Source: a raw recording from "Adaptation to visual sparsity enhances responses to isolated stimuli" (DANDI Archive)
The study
The authors image genetically targeted neurons of the fly's motion-vision pathways by two-photon microscopy while living, head-fixed flies view light and dark patterns. They ask how these neurons adapt to sparsity, that is, whether contrast changes are rare and isolated or dense.

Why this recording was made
It is one of a set covering several cell types. Here Tm3 neurons, ON-pathway medulla cells, express GCaMP6f (brighter when calcium rises) in a living female, 2-7 days old (UAS-GC6f, Tm3 driver). One optic-lobe plane, 930 nm excitation. Top panel: fluorescence. Bottom panel: difference from each pixel's median in the clip (grey none, white brighter, black dimmer). The clip is the first minute (0 to 59.69 s, 195 frames, about 0.31 s each) of 15 min; each frame averages 4 raw frames at a stated 13 frames/s, though the file also carries a rate of 3. Background was subtracted per frame, the image smoothed and enlarged 2x, contrast fixed. No bleaching correction was added. Spatial scale, orientation, stimuli and their times are not recorded. Speckle is photon noise; paired black and white edges may be motion, faint stripes stray light. The clip was not chosen for its content and may be uneventful.

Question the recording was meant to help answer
How does calcium in Tm3 neurons change, where and when, while the fly is shown visual patterns?

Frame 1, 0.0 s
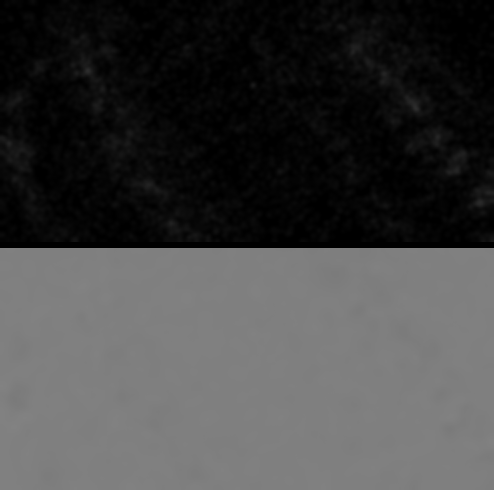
Tm3 neurons repeat column by column across the fly's medulla, each sampling a small patch of the visual world. From other work, their main input is the lamina neuron L1, which hyperpolarizes to light and releases the inhibitory transmitter glutamate. When light rises, L1 releases less, so Tm3 depolarizes, calcium enters and Tm3 excites targets that include the ON motion detector T4 in the deep medulla; GABAergic inhibition also shapes this ON response [PMC6845231]. The axon continues to the lobula. Tm3's response to a light flash is transient, whereas Mi1 settles to a plateau [PMC6845231]. The experiment asks whether this response is rescaled when contrast changes are rare rather than dense, and GCaMP6f reports the calcium, with a lag of a fraction of a second.

Here the Tm3 processes are quiet to weakly active. Their fluorescence is faint and gathers in oblique, patchy bands separated by dark neuropil, as expected if arbors from neighbouring columns align in layers; the clumps along the band are probably single-column terminals or small groups. Which layers these are cannot be told without orientation. The difference panel is nearly flat, with a few arbor patches slightly below their one-minute median, so calcium sits near or just under its typical level, with no response under way.

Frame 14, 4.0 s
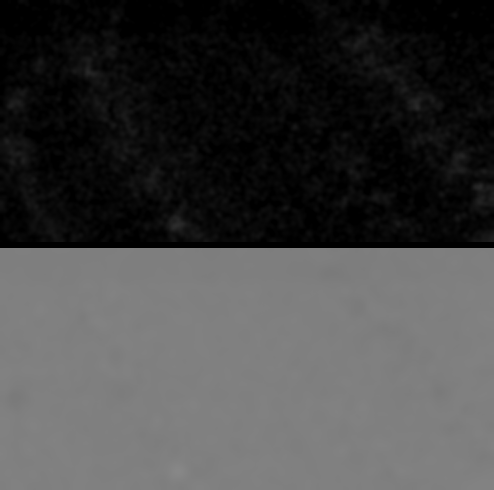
Most Tm3 arbors stay near their resting calcium level over these four seconds: the bands keep their patchy pattern, and small differences between frames are no larger than the noise. The exception comes at the end, when one clump at the lower end of the middle band nearly doubles its fluorescence, far beyond its own flicker. It was still at rest at 3.7 s, so calcium has begun to rise in one Tm3 terminal or a few adjoining ones within about 0.3 s.

Stray light steps up partway through the latest scan and stays raised over the rest of the field, so the display has probably just brightened over a wide area. Light would make L1 reduce its glutamate release in many columns at once. The clump need not be special: the lower part of the field is scanned last, so its cells have had slightly longer to respond when they are sampled. Whether the rise persists and spreads will decide if it is the onset of a shared response.

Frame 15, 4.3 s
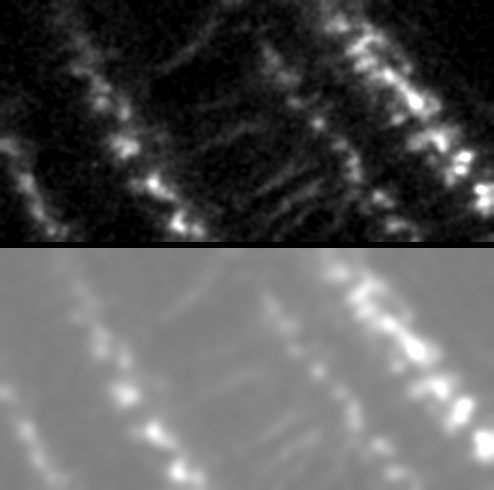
Tm3 cells across the imaged columns now become active almost together: within about 0.3 s calcium rises strongly along all four bands. The band nearest the upper right rises most and the deep spaces between bands stay near their median. Thin neurites crossing between bands brighten too, which fits Tm3 processes linking arbors in successive layers, so calcium probably rises along whole cells. The gradation between bands may reflect indicator level, arbor density or depth of focus.

Such synchrony points to a widespread ON step releasing many Tm3 cells from L1's glutamate at once. The stimulus is unrecorded, but the stray light that appeared at 4.0 s is now strong over the whole field, as a bright display would make it. That light cannot itself be the signal, because it would not outline arbors, and the clumps brighten in place, arguing against movement. The lone clump seen at 4.0 s also brightens further, so it was probably the first sampled part of this event rather than a separate single-column response.

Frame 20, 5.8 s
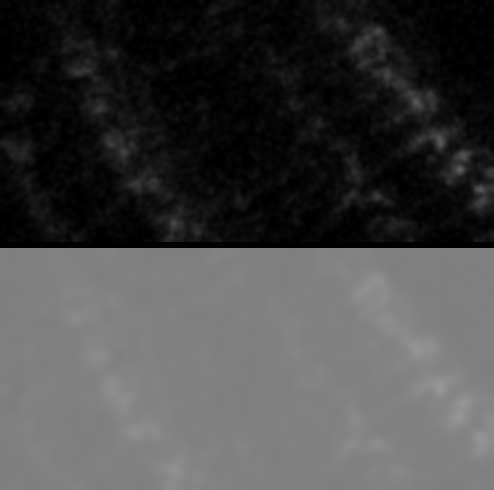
The Tm3 population ends its shared response: calcium peaks at 4.3–4.6 s, then drains from all the bands together over roughly 1.2 s, a slower fall than the abrupt rise. By 5.8 s the linking neurites have nearly faded into the background and only the strongest band, with traces of the others, remains above the median. This smooth decay in place supports a calcium transient over a laser or focus jump.

The bands do not follow identical courses. The leftmost band is already fading at 4.6 s, while the lower clumps of its neighbour hold level and the upper-right band reaches its peak, in places at the display's ceiling. Differences in drive or calcium clearance could cause this, as could a slight focus change.

The fall shows Tm3's transience directly. Stray light from the display stays strong at 4.9 s and drops out only during the 5.2 s scan, about 1 s after it appeared, yet calcium has already lost about a quarter to a third of its peak by 4.9 s. Tm3 therefore seems to adapt while the light is still on; renewed glutamate release from L1 when it dims, calcium extrusion and GCaMP6f unbinding probably shape the rest.

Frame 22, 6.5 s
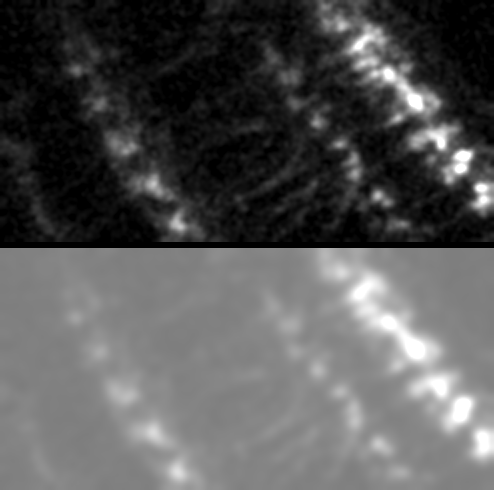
The Tm3 population fires a second shared calcium response about 2 s after the first, before calcium has fully returned to its median. Calcium is already climbing by 6.2 s and surges by 6.5 s, again highest in the upper-right arbors. Thin neurites crossing the neuropil reappear with the arbors, supporting activation along whole cells. Stray display light also returns, partway through the 6.2 s scan, so a second brightening over a wide area, again relieving Tm3 of L1's glutamate, is much likelier than spontaneous activity or a focus jump.

At 6.2 s the lower clumps are ahead along the two main bands, but this does not show that their columns were driven first: the field is scanned from top to bottom, so the lower arbors are sampled longer after the light has come on. By 6.5 s the upper-right band is bright throughout. The left main band responds less than it did the first time, most clearly at its upper end, and the leftmost band reaches only about a quarter of its earlier rise. These arbors may already respond less to a repeated step, although a slight focus change could contribute.

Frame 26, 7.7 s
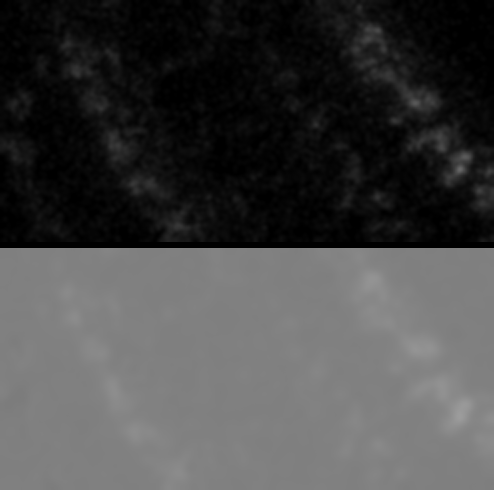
The Tm3 population ends its second response, with calcium falling steadily from the 6.5 s peak to modestly above the median by 7.7 s. The upper-right arbors lose roughly half their signal by about 7.1 s, and the linking neurites fade over the same period. The paired clumps dim in place, so this is again a calcium decay rather than tissue leaving focus.

Stray light is still strong at 6.8 s and goes out only during the 7.1 s scan, again about 1 s after it came on. Much of the fall therefore happens while the display is bright, so Tm3 is again transient within a light step, and the later tail is probably set by calcium extrusion and GCaMP6f unbinding.

In the left main band the uppermost clumps reach their peak only at 6.8 s, one frame after the lower ones, and fade more slowly, so the gradient along the band flattens. Those columns may be driven later or more weakly, and a scan delay within each frame adds a little to the difference. Two brief transients, the second somewhat smaller, fit Tm3's transience; two are too few to show adaptation across steps.

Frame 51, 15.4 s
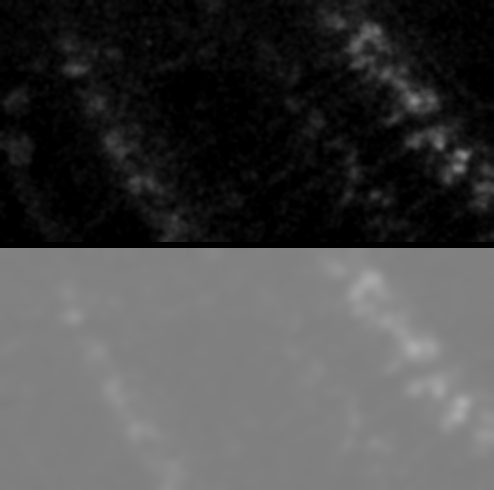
The Tm3 population fires to a regular series of light steps, one response about every 2.0 s. After the responses at 4.6 and 6.5 s, calcium peaks again at 8.6, 10.5, 12.6 and 14.8 s and falls most of the way to its median between peaks; the raised state at 15.4 s is the decay of the latest one. Stray display light comes on just before each rise and lasts about 1 s, so these are almost certainly wide-field ON flashes acting through L1. An intrinsic rhythm would not follow the display, and two other Tm3 flies recorded in the same way peak at nearly the same clip times.

The flashes cast similar stray light, yet the responses shrink. The mean rise over the field falls from its first value to about three fifths at 8.6 s and half at 14.8 s, most steeply in the left main band and the linking neurites. The upper-right arbors fall less, although saturation of the first peaks hides part of their loss. Resting fluorescence does not drop, so bleaching is not the cause. Adaptation to repeated steps is the likeliest reading, with slow focus change the main alternative. The leftmost clumps stay near their median.

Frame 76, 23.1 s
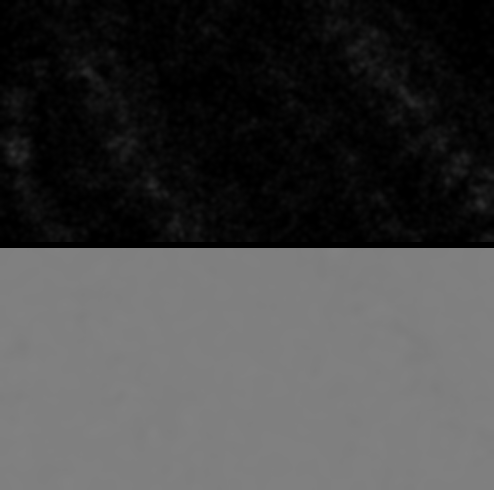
The Tm3 population answers one more light step, the seventh, then falls silent. Calcium peaks at 16.6 s along the upper-right arbors, the finer row beside them and, weakly, the linking neurites; by 17.8 s it is close to its median, and it stays flat in every frame from about 18.5 to 23.1 s. The roughly 2 s recurrence has stopped.

The silence follows the stimulus. Stray display light accompanies this response for about 1 s, disappears by 17.5 s and does not return, so the flashes have simply ended and nothing relieves Tm3 of L1's glutamate. Adaptation shrank the responses, the last one raising mean calcium about half as much as the first, but it did not silence the cells. The leftmost clumps keep their resting fluorescence, so lost focus or laser power is unlikely.

In the left main band the upper clumps reach their peak at 16.9 s, after the lower ones at 16.6 s, as in several earlier flashes. Their columns may be driven slightly later or more weakly.

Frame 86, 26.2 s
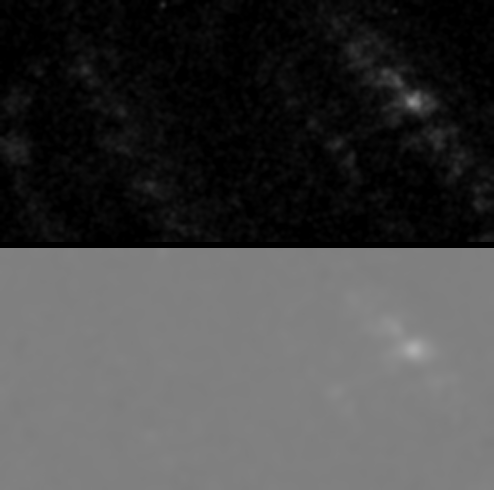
A small group of Tm3 processes breaks the silence with the first clearly local response of the clip. All bands remain at or close to their median through 25.5 s, about 7 s of quiet; calcium starts to rise in one clump of the upper-right band at 25.8 s, and by 26.2 s it is sharply raised there, more weakly in its upper neighbours, and hardly at all farther along or in the left bands.

A fainter rise appears across from this clump in the finer row, as expected if one column's Tm3 cells were active in two layers, though continuity between them cannot be traced. A focus or laser jump would not pick out one clump like this. Stray light creeps up from about 24.6 s and stays far weaker than during the flashes, so a small or distant bright area has probably appeared on the display. Tm3 has a small receptive field, so a light increment over a small patch of visual space, relayed through few L1 cells, is the likely cause. Two other Tm3 flies also begin to respond between about 25 and 27 s, which makes spontaneous activity unlikely. The strength shows that these cells stayed responsive during the pause.

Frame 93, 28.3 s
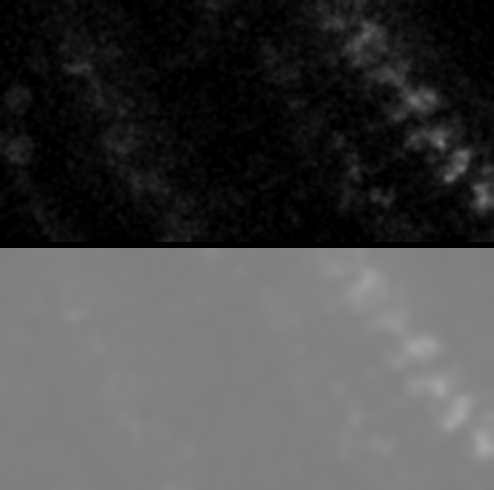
The Tm3 population turns the local response into a wave that recruits columns in sequence, so the 26.2 s event was the leading edge of a widespread response. Calcium rises first in the starting clump, then farther along the upper-right band in both directions, reaching the upper arbors and the middle clumps by 26.8 s. The clump at the lower end is still dim at 26.8 s, about 1 s after the start; it rises at 27.1 s and peaks at 27.4 s, when the first ones have begun to fade, and it stays among the brightest at 28.3 s.

The finer row roughly repeats this order opposite the same clumps, as expected if the same columns' Tm3 cells are active in two layers. The left main band joins by 26.8 s, and there too the lowest clump comes last and rises least.

Because columns map visual space, a bright edge or pattern moving or expanding across the eye probably relieves successive Tm3 cells of L1's glutamate. Two other Tm3 flies respond within about half a second of this peak, not at exactly the same moment, as expected if the same pattern reaches their imaged columns at different points of its path. A spontaneous wave is therefore unlikely.

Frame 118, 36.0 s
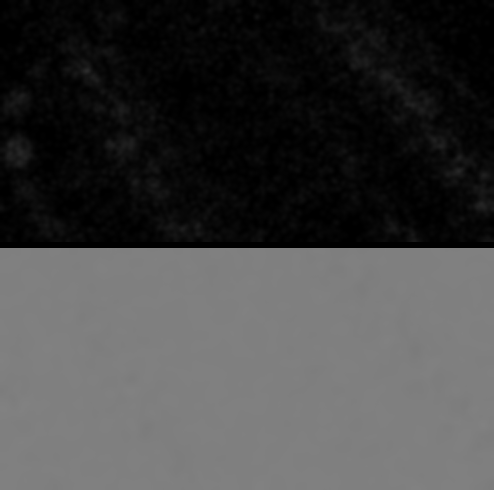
The Tm3 population ends the wave and falls silent again. Calcium drains from the upper-right arbors within about 1.2 s, reaching its median by 29.5 s, and every frame from then to 36.0 s stays flat. The lower clumps, recruited last and still bright at 28.3 s, reach baseline with the rest by then, so no column shows a prolonged response. The finer row sinks almost into the background.

The resting arbors and leftmost clumps remain visible, so the cells have not simply left focus. Stray light fades back by about 30–31 s, so most likely nothing is relieving Tm3 of L1's glutamate: the scene may be steady, or only darkening. Tm3 could be inhibited by dark changes without our seeing it, because resting GCaMP6f signal is already near the noise.

Unlike the opening series, this wave has no successor for at least 6 s. An isolated response bracketed by silences would fit rare contrast changes. Silence itself cannot reveal adaptation; the size of the next response would be more informative.

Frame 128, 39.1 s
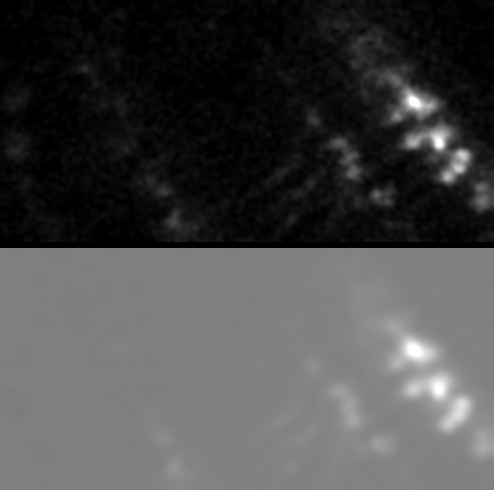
A contiguous group of Tm3 columns ends the silence, which lasted until about 37.5 s. By 38.2 s calcium is rising in three neighbouring clumps of the upper-right band, and it surges by 38.5 s. The dark gaps between clumps suggest separate columns or small groups. The finer row opposite joins with them, as expected if whole cells are active.

The group then fires twice. Calcium falls by about a quarter in all three clumps and in the finer row at 38.8 s, and climbs again by 39.1 s. This second rise is strongest in the uppermost clump, now the brightest, while the lower two only regain their earlier level; the band above begins to brighten and the linking neurites appear. The drop is about as fast as Tm3's usual decay, so the drive probably paused or the cells adapted for a few tenths of a second before more light arrived.

The left main band stays at rest through the first surge and its lower clumps rise only faintly, at 39.1 s. Conduction along a neurite takes milliseconds, so these arbors belong to different columns or are weakly driven. An ON edge or patch reaching successive columns through L1 is likely. The strong response shows that these cells stayed responsive through the pause, but without stimulus contrast it cannot show a change in gain.

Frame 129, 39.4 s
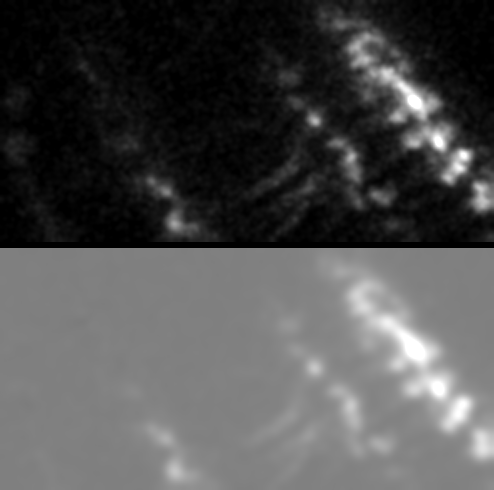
The Tm3 response now spreads from its starting group into columns on both sides, so the upward shift noted at 39.1 s was only part of an outward recruitment. Within about 0.3 s calcium surges through the upper length of the upper-right band and also in the clump at its lower end, while the three clumps that began the event stay high.

In the finer row, a small upper clump brightens together with the band's upper arbors. This matching order supports the idea that the same columns' cells are active in two layers. The linking neurites strengthen, and the left main band's lower clumps rise clearly, so those arbors were partly delayed rather than just weakly driven. The leftmost clumps stay near their median.

The wave at 26-28 s also spread both ways from a local start and reached the lower end late. An expanding or moving bright pattern acting through L1 could produce this. A spontaneous wave is unlikely, because two other Tm3 flies also respond within about a second of this one, between 39 and 41 s.

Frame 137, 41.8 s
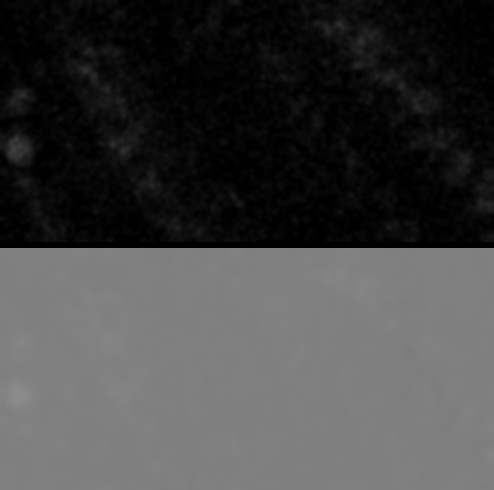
The Tm3 response finishes as a travelling wave that switches on new arbors while the first ones shut down. At 39.7 s the upper-right band is still bright; by 40.3 s its starting clumps have lost most of their signal, while its upper end stays brightest. The left main band has meanwhile activated from its lower clumps, which peaked at 39.4 s, to its upper ones at 40.6 s, and a neurite higher in the tissue has lit up as the lower ones faded. This matched order makes it likely that each neurite links one column's arbors in both bands, so the bands are probably layers of one neuropil, with the late-recruited clumps belonging to late columns.

The lower of the leftmost clumps and the strand below it also rise clearly, the upper clump weakly, so they are not simply unresponsive. They peak with the left band's upper clumps at 40.6 s and then fade, which fits calcium better than focus, although one clump stays slightly raised. Elsewhere calcium drains to near its median by 41.5–41.8 s. A bright edge crossing the eye would explain the sequence.

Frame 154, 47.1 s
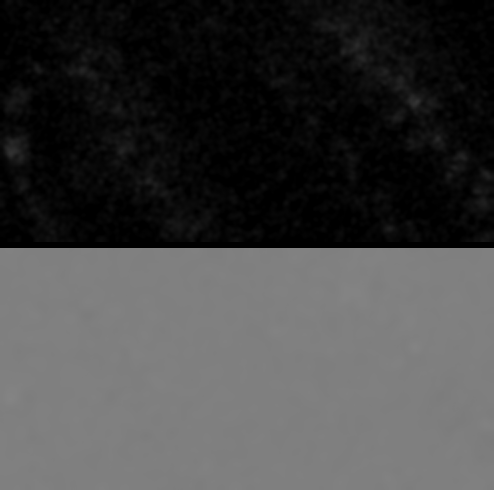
The Tm3 population is silent again: after the travelling wave, all bands stay at or within noise of their median from 42.8 to 46.8 s. At 47.1 s the upper arbors of the upper-right band rise slightly, by several times their usual flicker, while the lower clumps do not, so a new response may just be starting there.

The lower leftmost clump is the last to settle. It is still raised at 41.8 s, fainter at 42.8 s and near its median by about 43.7 s, fading roughly half as fast as the arbors while its outline stays in place. That favours slow calcium clearance over the focus change I considered. A compact, rounded compartment with little membrane for its volume would clear calcium more slowly than thin arbors, so these clumps are probably cell bodies: they are smooth discs, and at 37.2 s this one showed a bright ring around a dark centre, as indicator kept out of a nucleus would. Tm cell bodies lie in the medulla cortex, outside the distal layers [PMC6797552], so the left main band is probably a distal layer and the upper-right band a proximal one.

The silence, like those before it, probably means that nothing is relieving Tm3 of L1's glutamate. It does not show a loss of responsiveness.

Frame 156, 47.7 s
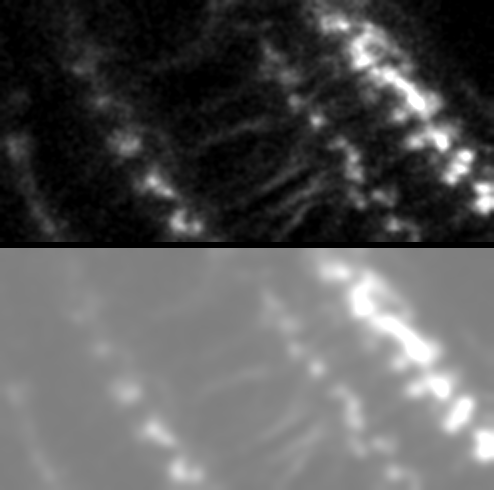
The Tm3 population breaks the silence with a nearly synchronous response across the imaged columns, unlike the local starts at 26.2 and 38.2 s. By 47.4 s calcium has risen along the whole upper-right band, with the finer row, lower linking neurites and lower left-band clumps faintly joining; by 47.7 s all are much brighter.

The synchrony resembles the 4.3 s event, but the stray light does not: it swells weakly over about half a second rather than stepping on strongly. A wide flash is therefore less likely than a bright edge or bar that meets all the imaged columns almost at once, for example one lying along their row, releasing them from L1's glutamate together. Two other Tm3 flies peak at the same moment, so spontaneous synchrony is unlikely. The left band's upper clumps and a higher neurite become clear only at 47.7 s, so those columns may be slightly delayed or more weakly driven.

The left band's lower clumps rise without the lag seen at 38-39 s, further supporting activation along whole cells. The strand below the leftmost clumps also brightens; the lower clump more than doubles and the upper one changes little. The cells clearly remained responsive, but saturated arbors prevent comparing gain.

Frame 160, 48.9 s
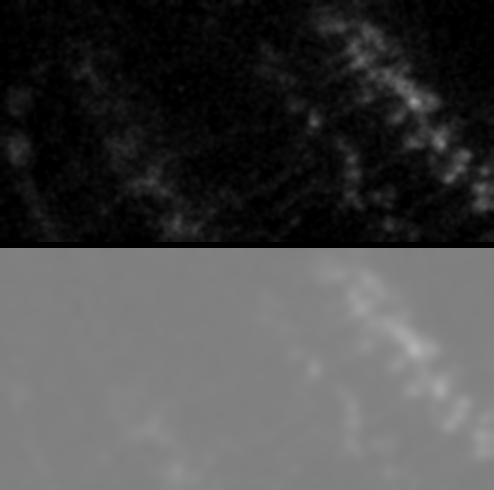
The Tm3 population ends this response nearly in unison. Calcium holds close to its peak until 48.0 s, although some clumps already dim, then drains from all the bands together, leaving the upper-right arbors modestly above their median by 48.9 s. No set of columns shuts down first, unlike the wave at 39-42 s, which supports a drive that reached and left these columns together. Stray light stays weak and ebbs gradually, so a bright edge or bar lying along the imaged row fits better than a wide flash: Tm3's transience or renewed glutamate release from L1 could end the response, while calcium extrusion and GCaMP6f unbinding shape the tail.

The linking neurites fade sharply by 48.3 s and are almost lost by 48.9 s. Thin processes may clear calcium faster, but having risen less, they also reach the noise sooner; the same applies to the left main band. The strand below the leftmost clumps fades quickly, whereas the lower clump, having risen less, keeps some of its rise to 48.9 s. Slow clearance there fits a rounded cell body rather than a thin arbor.

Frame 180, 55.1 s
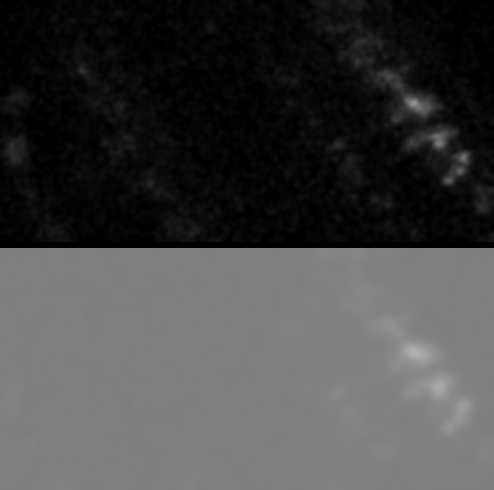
A contiguous group of Tm3 columns starts a new local response after about 4 s of silence. Calcium from the previous event has almost drained by 49.8 s, and every frame from 51.1 to 54.5 s stays at the median. A faint rise begins at 54.8 s, and by 55.1 s calcium has risen in three neighbouring clumps of the upper-right band, a pattern like the start at 38.2 s, while the clump at the band's lower end stays near rest and the left main band is silent.

The upper part of the band, which carried about half as much raised calcium as the brightest of these clumps when the last response decayed, now has only about a fifth as much. Differences in indicator level therefore cannot easily explain the local start: these columns are probably driven first or most. The finer row opposite them brightens slightly, consistent with the same columns' cells being active in two layers.

A bright patch or edge relieving a few columns of L1's glutamate is likely; weak stray light has again been building since about 53.5 s, before any calcium rise. The earlier local starts spread, so this may be another leading edge rather than a confined response.

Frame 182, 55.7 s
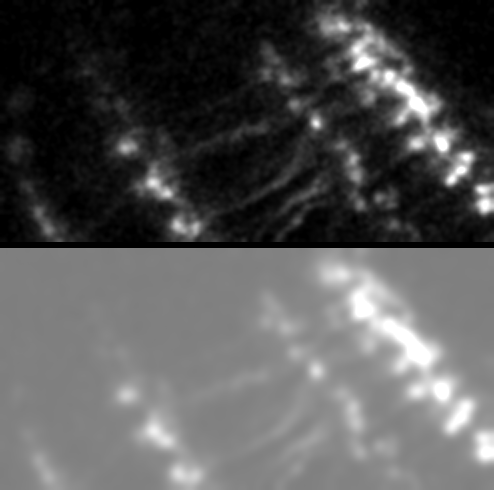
The Tm3 population turns the local start into a widespread response within about 0.6 s, so 55.1 s was another leading edge. By 55.4 s the three starting clumps surge, while the arbors above them and the clump at the lower end rise moderately and the topmost arbors only slightly; by 55.7 s all have caught up to near their peak, several at the display's ceiling. Since they end almost as bright, late recruitment explains the gradient better than weak drive, though saturation limits that comparison.

The other layers follow the same order. In the finer row the lower clumps precede the upper ones, and in the left main band the two lower clumps precede the next one up, with the uppermost still near rest, as the linking neurites strengthen. This supports successive columns activating along whole cells. The leftmost clumps stay near rest while the strand below them brightens.

The lower end joined about 1.3 s after the start at 25.8 s, but here about 0.6 s after it. An ON pattern reaching columns through L1 at varying speed or direction could explain this. Two other Tm3 flies respond in the same second, so a spontaneous wave is unlikely.

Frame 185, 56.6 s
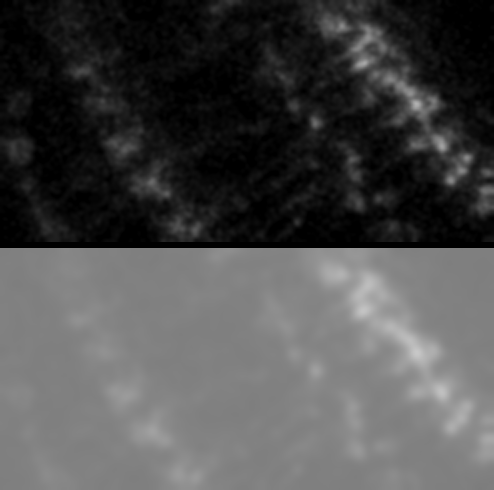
The Tm3 population ends this response almost in unison, although its columns switched on one after another. From 55.7 s calcium falls steadily along the whole upper-right band, with no clear hold at the peak, and by 56.6 s it is only moderately above the median. The starting clumps and the late-recruited lower end dim together, unlike at 40.3 s, when the first columns shut down ahead of the rest. A shared end to the drive, such as light dimming and L1 releasing glutamate again, would explain this. However, a stagger of about 0.6 s could be hidden by saturation and slow GCaMP6f unbinding.

In the left main band the lower clumps fade while the faint upper ones rise slightly, perhaps the last columns to be recruited. Those clumps also turn broader and more diffuse, and the leftmost clumps look sharper, so slight tissue movement probably contributes. The linking neurites nearly vanish by 56.6 s, having risen less.

